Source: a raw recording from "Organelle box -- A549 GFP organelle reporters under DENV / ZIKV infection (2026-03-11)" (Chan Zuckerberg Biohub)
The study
Live A549 human lung adenocarcinoma cells, each well carrying one GFP-tagged organelle marker, are imaged in 3D every 6 h on a spinning-disk confocal in two uninfected wells, a Dengue-infected well and a Zika-infected well.

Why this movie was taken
It is one uninfected control field (well B4) from a collection made to compare organelle markers with and without virus; nobody chose it for what it shows. Left panel: GFP-tagged RPL36, a marker for ribosomes, as the archive's maximum projection, which may not span the full cell depth. Right panel: label-free phase of the same field, one plane, reconstructed from brightfield. 0.353 µm per pixel. Only 4 frames, at 0, 6, 12 and 18 h after the first; in the infected wells filming began a few hours after virus was added. Cells can move, divide or detach unseen between frames. GFP is reduced in size and shown with gamma 0.7 and fixed contrast; the brightest parts can saturate. Bleaching, drift and focus are not corrected. Predicted nucleus and membrane channels are not shown. Fields of one well may overlap and are not independent replicates.

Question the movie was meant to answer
Without virus, where is the RPL36 signal in the cells, and do its distribution, its brightness or the cells themselves change over 18 h?

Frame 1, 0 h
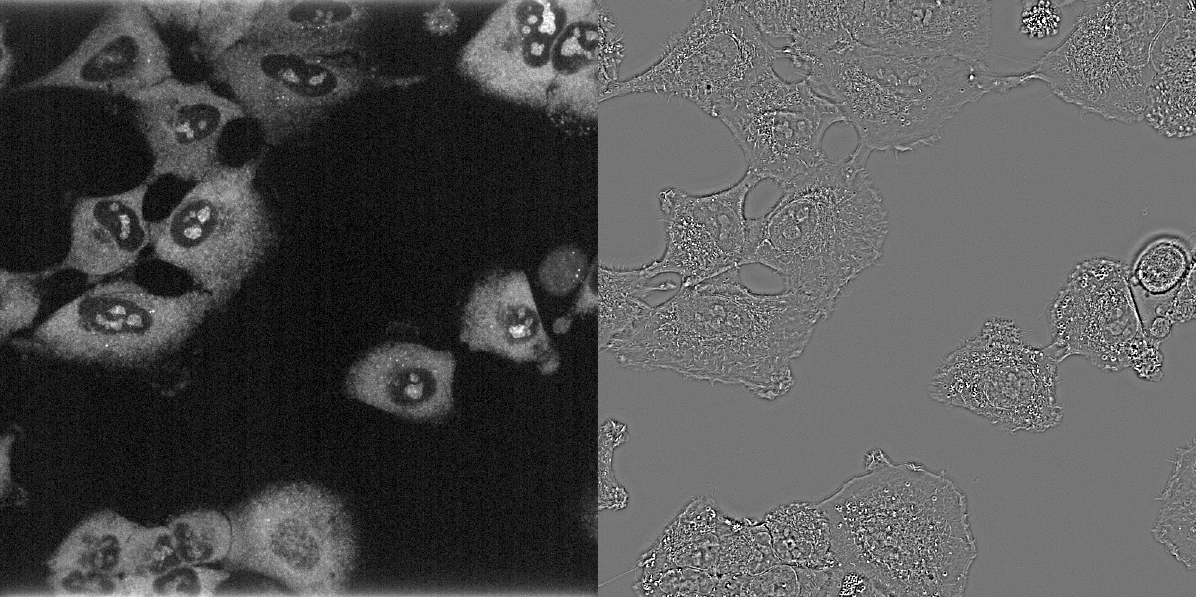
These A549 cells are building and using ribosomes, and tagged RPL36, a protein of the large (60S) subunit, marks both ends of that route. From other work, RPL36 is made in the cytoplasm, imported into the nucleus and assembled with ribosomal RNA in nucleoli. The pre-60S particles are then exported and mature in the cytoplasm, where they join small subunits to translate mRNA. The signal fits this: most nuclei hold one to several bright, often lobed nucleoli in a dark nucleoplasm, surrounded by a fairly even cytoplasmic signal. The dim nucleoplasm suggests that little RPL36 resides there, but a still image cannot measure synthesis or export, or separate free protein from assembled ribosomes.

The cells are subconfluent, spread in islands joined by narrow bridges, with open substrate to move into. Cytoplasmic signal fades toward the flat margins that phase shows, probably because thin lamellae contain less cytoplasm. One large cell in the lower group has a grainy nuclear region without clear nucleoli, perhaps because cytoplasm overlies it in the projection. A rounded cell at the right has faint, even signal and could be mitotic or detaching.

Without virus, the later frames will test how stable this nucleolar–cytoplasmic pattern is as cells move, grow and perhaps divide, the baseline for judging infected wells.

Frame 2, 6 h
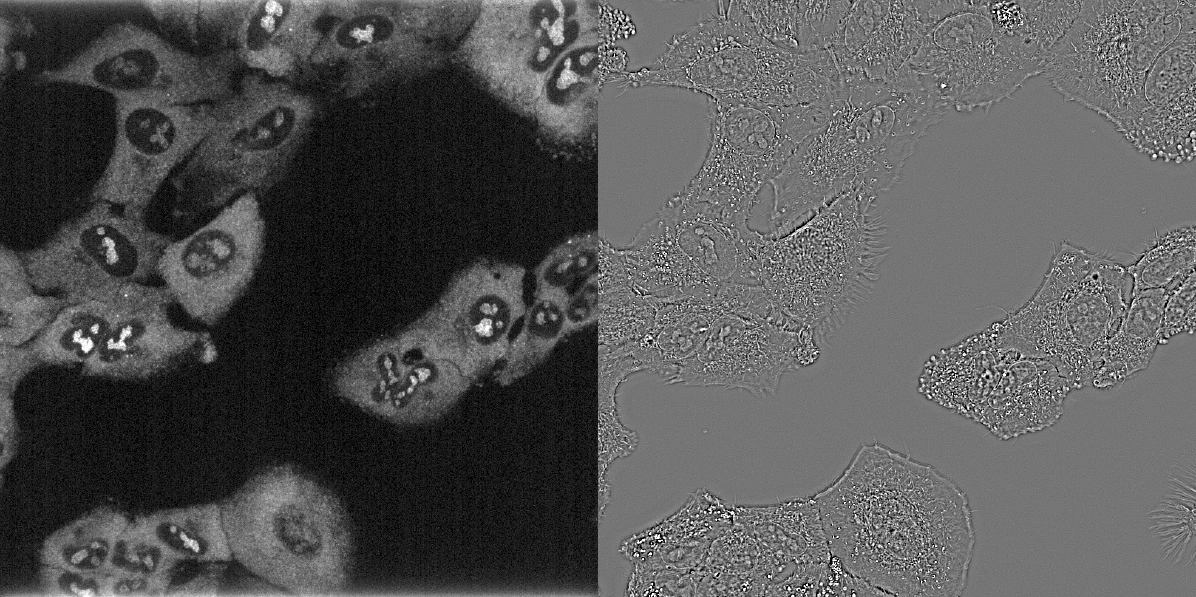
The cells keep the nucleolus–cytoplasm pattern while moving and probably dividing. In the left island, the lowest cell, which had one long nucleus, now has two adjacent nuclei with very bright, branched nucleoli; in the isolated pair, one cell, which had a single oval nucleus, likewise now holds two closely apposed nuclei or lobes. Mitosis during the gap is likely, but without clear boundaries I cannot tell separated daughters from a binucleate cell. Nucleoli disassemble in mitosis and reform as rRNA synthesis resumes, so bright nucleoli could reflect renewed ribosome assembly, or simply thickness. The rounded cell at the right is gone and small spread cells lie near its place, favouring mitosis over detachment.

The left island closes most of its gaps as cells spread and shift. One cell there has pulled in its free margin, leaving probable retraction fibres. Its nucleoli lose about 30% of their RPL36 signal while its cytoplasm stays as bright as before. Thicker cytoplasm above the nucleus would not dim them, because a maximum projection keeps the brighter layer. They may be loosening as the cell enters mitosis, when other work shows that adhesions are lost (PMC9106588) and nucleoli disassemble (PMC7397901), or they may have risen partly out of the imaged depth. The large lower cell now shows dim nucleoli, so their earlier absence was temporary or a matter of projection.

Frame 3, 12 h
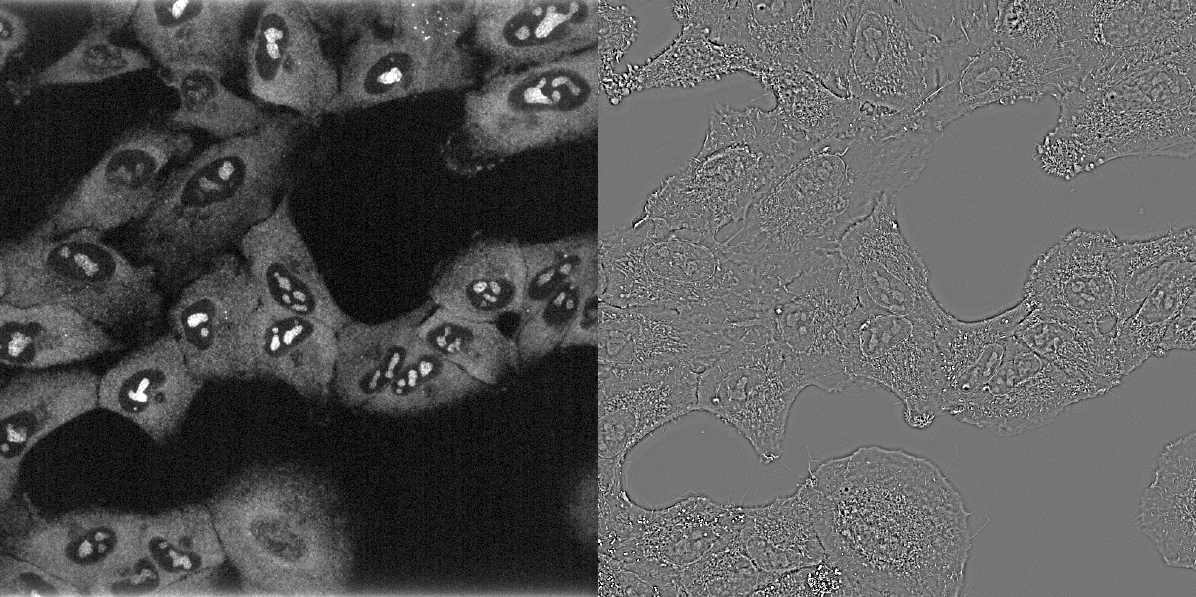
The left island's cells have grown in number and advanced until they join the former isolated pair, closing that gap with a continuous bridge. The two neighbouring nuclei with very bright nucleoli probably now lie in separate, well-spaced cells, which would make them daughters of a completed division. The retracted cell beside them is probably now the close pair of nuclei on the leading side, which supports early mitosis at 6 h, though 6 h gaps leave identities uncertain. In the former isolated pair, the single-nucleated cell, whose nucleus covered about 215 µm² at 6 h, is replaced by two bordering cells with nuclei of about 160 µm² each, probably another division, though an arriving neighbour could look alike. Its partner still holds two apposed nuclei about 10 µm apart with no visible border. Since that cell had one oval nucleus at 0 h, mitosis with unfinished or failed cytokinesis fits better than a lobed nucleus.

RPL36 keeps its nucleolar–cytoplasmic pattern throughout. Of the left island's probable daughters, one has rounder, more compact nucleoli and the other a bent, V-shaped one, so they do not change alike. The bridge's new pair has dimmer nucleoli than its presumed parent, so bright nucleoli do not mark every new daughter. The large lower cell's nucleoli remain faint, inside a nucleus brighter than its neighbours' nucleoplasm, which suggests projected cytoplasm or focus rather than little nucleolar RPL36.

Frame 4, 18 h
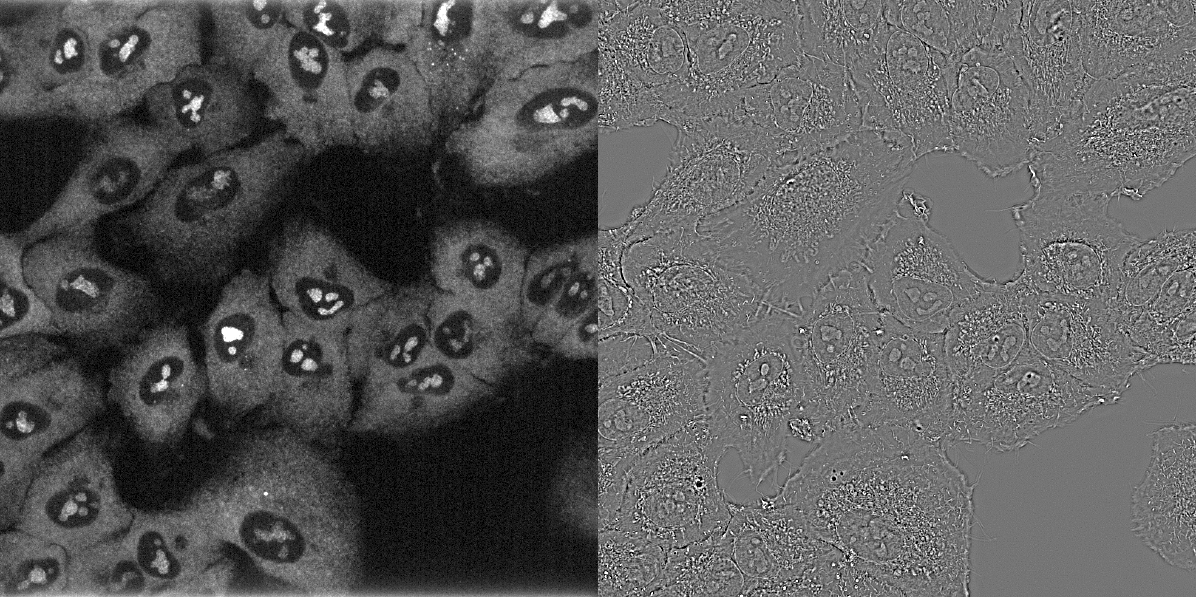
The uninfected cells keep spreading and joining, while RPL36 stays mainly in nucleoli and cytoplasm, as expected if ribosome assembly and use continue. The lower groups meet around a shrinking gap, and a thin sheet from the upper-right cell reaches the bridge cells in phase but holds little RPL36, consistent with ribosome-poor lamellae. One probable daughter bordering the lower gap likewise reaches across it with a thin, ribbed process, which extends roughly 10 µm farther than its tip did at 12 h while its RPL36-rich body stays in place. Its ribs could be folds in an advancing sheet, or fibres left by partial withdrawal between frames.

The large lower cell, now also joined to the advancing group, shows a dark nucleus with distinct lobed nucleoli. Its cytoplasm is about a fifth dimmer than at 12 h, so the cell has probably flattened and left less cytoplasm over the nucleus, though focus may contribute. In the close pair, nucleoli are fewer or rounder, which fits coalescence, a process that takes hours in human nuclei (PMC6879204). The bridge cell's apposed nuclei, if correctly followed, have turned and moved to about 15 µm apart, as separating daughters might, but no border is clear between them. Individual nucleoli brighten or dim without a shared direction. Cytoplasmic signal does show one: it is about 20% lower than at 0 h, probably because spreading thins the cells, though bleaching could contribute.

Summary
Tagged RPL36 marks ribosome production: from other work, ribosomal proteins enter nucleoli, assemble into pre-60S particles and leave to work in cytoplasmic ribosomes, although part of the imported protein is never assembled and is degraded in the nucleus (PMC1885954). At 0 h, subconfluent cells show bright nucleoli in dark nucleoplasm, surrounded by cytoplasmic signal. By 6 h the left island has closed most gaps, two cells' single nuclei have each apparently become two, one pair with bright, branched nucleoli, and a rounded cell at the right is gone, with small spread cells nearby. By 12 h the bright nuclei probably lie in separate cells, a close pair has replaced the cell that retracted at 6 h, another cell of the former isolated pair has probably divided, and the island joins that pair. By 18 h the lower groups have met around a shrinking gap, and the large lower cell shows clear nucleoli. The cells therefore spread, connect and probably divide while keeping the same RPL36 pattern. No division was seen directly, and cells entering the field may add to the rise in number.

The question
The movie answers this partly. Location is clear: in all four frames RPL36 is strongest in the nucleoli of most cells, lower in cytoplasm, and weakest in nucleoplasm and thin margins; in a few cells the nucleoli are no brighter than the cytoplasm. This overall distribution does not change, although nucleoli change shape between frames. Brightness does change in the cytoplasm, which falls about 20% from 0 to 18 h while the RPL36-positive area grows from about 40% to 70% of the field. Three other uninfected fields show falls of about 17–26%, so this is baseline behaviour, probably thinning as cells spread, perhaps with bleaching. Nucleoli show no shared trend cell by cell, and the brightest are clipped and cannot be compared. The cells clearly become more numerous and connected, from about 20 to about 30 nuclei in view. This one field cannot represent all uninfected cells, and it cannot show what virus changes.

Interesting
1. Nucleoli change differently in probable daughters. In the close pair they become fewer or rounder from 12 to 18 h, which fits coalescence after mitosis. In the bright pair, one nucleus gains a compact nucleolus and the other keeps a bent or two-lobed one. Confidence is low to moderate, since identities cross 6 h gaps. Test: image every few minutes with a chromatin marker and a nucleolar protein, and label new rRNA.

2. The retracting cell's nucleoli lose about 30% of their signal by 6 h with no change in its cytoplasm, and a close pair of nuclei lies near its place at 12 h. This could be nucleolar loosening before mitosis, or nucleoli rising out of the imaged depth. Confidence is low to moderate. Test: full-depth stacks with a cell-cycle reporter.

3. The large lower cell stays large and single-nucleated, with faint nucleoli until 18 h. It could be polyploid, or slow to cycle, but its nucleus, about 300 µm² at 18 h, is no larger than another cell's in this field. The nucleolar change probably reflects flattening or focus. Confidence is low. Test: measure DNA content and integrated RPL36 through the full depth, then follow it through a longer movie.

